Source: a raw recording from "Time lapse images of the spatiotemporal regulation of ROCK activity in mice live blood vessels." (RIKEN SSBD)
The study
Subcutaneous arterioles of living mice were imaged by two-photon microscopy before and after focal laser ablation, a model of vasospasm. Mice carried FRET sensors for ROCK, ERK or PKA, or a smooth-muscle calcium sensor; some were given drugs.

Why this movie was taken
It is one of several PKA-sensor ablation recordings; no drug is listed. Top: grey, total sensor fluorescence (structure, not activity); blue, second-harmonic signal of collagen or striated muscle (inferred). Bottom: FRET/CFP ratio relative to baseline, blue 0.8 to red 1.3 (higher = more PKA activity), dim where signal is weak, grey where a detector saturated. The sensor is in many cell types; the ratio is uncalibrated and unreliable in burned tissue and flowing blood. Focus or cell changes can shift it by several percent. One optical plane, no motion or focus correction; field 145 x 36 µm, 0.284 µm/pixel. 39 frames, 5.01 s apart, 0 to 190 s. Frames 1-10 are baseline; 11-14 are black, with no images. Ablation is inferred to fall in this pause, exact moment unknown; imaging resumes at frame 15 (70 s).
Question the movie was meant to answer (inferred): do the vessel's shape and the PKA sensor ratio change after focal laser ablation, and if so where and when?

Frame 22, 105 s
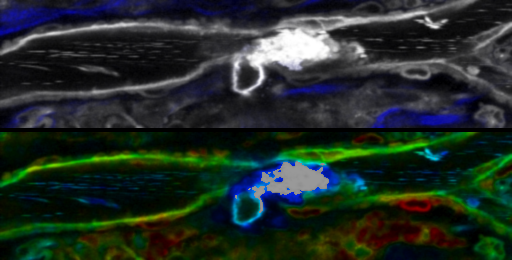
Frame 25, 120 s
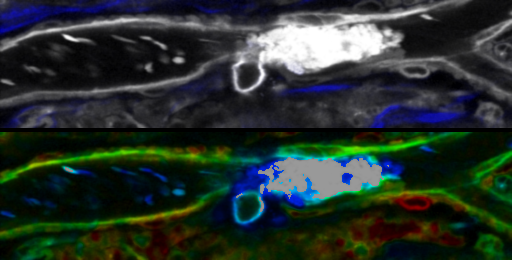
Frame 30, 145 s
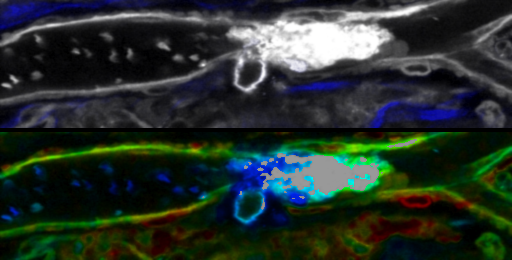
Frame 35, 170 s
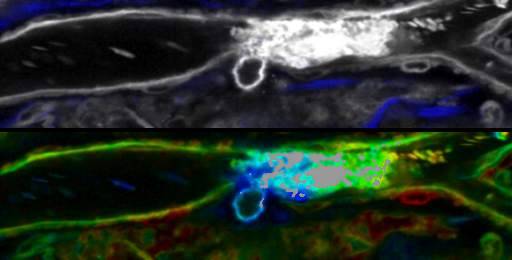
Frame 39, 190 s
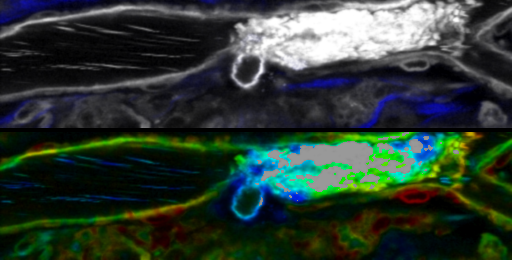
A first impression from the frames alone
The PKA ratio rises inside the formed plug as a graded front, highest at the downstream tip and lowest at the injury end. Seen: at 120-130 s the readable plug is uniformly low, like flowing blood. From about 135-145 s the downstream end rises to mid-scale, and by 155-175 s that higher ratio occupies roughly the tip third. The injury end changes later and less, from very low to low. At 180-190 s low-ratio material reappears along the upper wall and near the tip, with higher-ratio bodies still at the outermost front. Age alone does not explain the order, because the injury end contains the first-formed clump yet stays lowest. Established: PKA restrains platelet activation, and clots have a more activated core and a looser shell. Inference: platelets sheltered downstream, in slow blood beside cAMP-raising wall cells, may gain PKA activity after they aggregate, while the injury-side core stays suppressed by agonists such as thrombin or ADP. This would be a live map of a brake on thrombus growth. The main caution is that the saturated area shrinks over the same period, so dimming, bleaching or near-saturation could also shift the ratio.

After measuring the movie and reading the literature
Clot's downstream tip gains PKA signal after forming
In one mouse arteriole, the sensor signal for the clot-restraining enzyme PKA rose at the downstream end of a clot within about 35 seconds of that end filling, and hardly at all beside the laser burn; earlier work is cited as having seen similar PKA activity in downstream platelets.

This rests on one plug in one movie. The tests that would name the cause (dead sensor, drug block, platelet marker, raw channels) cannot be run here, so what is shown is a sensor-ratio change; PKA and its source are inferred.

After a laser burn on this mouse arteriole a bright mass, most simply a platelet plug, fills the lumen by about 120 s. With saturated pixels and a margin removed and brightness matched, its downstream tip goes from 0.83 at frame 24 to 1.12 at frame 36; the burn end moves only from 0.82 to 0.85. At frame 36 the ratio climbs steadily along the plug from 0.86 to 1.12. The colour scale bottoms out near 0.82, so the burn end may have changed more than can be seen, and the apparent order of onset is less secure than the gradient.

Could processing make this? The movie is one optical plane with spatial smoothing, clipping and saturation masks, not a projection. Smoothing and clipping can blur edges and hide low values, but the ratio hardly follows brightness, the plug is still and static wall and burn ring are flat. Loose bodies beyond the tip change too: 11 of 14 detections are low in frames 20-23, 40 of 47 are high in frames 34-39, when 38 of 38 upstream are low. Material moving through the plane could contribute to those bodies.

Age does not order it: older pixels are lower at a given position. Tissue and wall rise before the plug, and bodies in slowed upstream blood rise from 0.83 to 0.96, more near the wall. A mediator building up in slow blood fits. Against it, the tip has no gradient toward the wall, and upstream blood had been slow for some 25 s before any rise. Suppression by thrombin or ADP is untested and the core is mostly saturated; burn light may lower the injury end.

None of three other movies repeats the graded rise. One has a few high bodies stuck downstream of the burn; one plug is saturated and its readable rim stays low; one has no plug.

The source paper was not found. The nearest paper I opened, Wen 2018, maps a periphery-high cGMP gradient attributed to shear, and cites Hiratsuka 2017 for raised PKA activity in platelets leaving the downstream side of an aggregate. I could not open Hiratsuka, which may hold the whole finding. What may be new is only that position, not age, orders the rise in a static plug. I file it as a real signal and a new case of a known kind.

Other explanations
1) Saturation, dimming, bleaching. For: saturated fraction falls over the same frames. Against: brightness matching, weak brightness dependence, loose bodies, flat static wall. About 7% as main cause. 
2) Burn light or damaged platelets hold the injury end low. For: low burn ring 0.88 and censoring floor. Against: material attached upstream beside the burn rose 0.83 at frame 26 to 0.93 at frame 39. About 40% as a contributor to the gradient; it does not explain the tip's rise. 
3) Time since arrest alone. Came out against: tip filled last yet rises first, and age correlates negatively. Under 5% as the full account. 
4) Agonists (thrombin, ADP) suppress PKA in the core, the first reader's idea. Fits the low injury end and the negative age effect, but untested, the core is largely saturated, and a review says PKA rises almost together with ERK in contracting aggregates. About 25%. 
5) pH, calcium or shape acting on the fluorophores: no control, about 12%. 
6) Motion artefact or out-of-focus wall light. Moving bodies are low and high in one frame, and tip rows show no wall gradient. Under 5%.

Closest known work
Nearest paper OPENED: PMC6191445 (Wen 2018). Its own data: platelet cGMP sensor, laser or mechanical injury in mouse arterioles, periphery higher than core, dependent on platelet NO-GC, attributed to shear. Same: inhibitory cyclic-nucleotide signal graded across a live thrombus. Differs: cGMP, not PKA, and shear-driven. It also cites Hiratsuka 2017 for increased cAMP-dependent kinase activity in platelets detaching from the downstream side of the aggregate. 
Nearest result, NOT opened: Hiratsuka et al. 2017, J Thromb Haemost 15:1487 (no PMC id found). As cited: PKA sensor mice, downstream detaching platelets high. That is close to the finding and its full text may contain all of it. 
PMC7383902 (opened) summarises it: ERK rises at the core of contracting aggregates and PKA almost simultaneously. 
PMC5514131 (one passage opened): prostacyclin destabilises aggregates. PMC13004377 (search abstract only): model of thrombin-confined core. 
Left as possibly new: position rather than age orders the rise within one static plug.

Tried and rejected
Column bins without excluding the wall gave falsely high early ratios; replaced by narrower rows and an opened mask. The first count of downstream bodies included static wall (positions 481,35 and 500,20); recounted with static structures removed. Time since arrest as the full cause: rejected. A wall-directed gradient inside the tip: looked for, not found. The x 352-376 sigmoid hit its bound and was dropped. The near-wall test gave no consistent sign in frames 25-28 and one negative frame (29) without a difference in medians. The saturated centre could not be read.

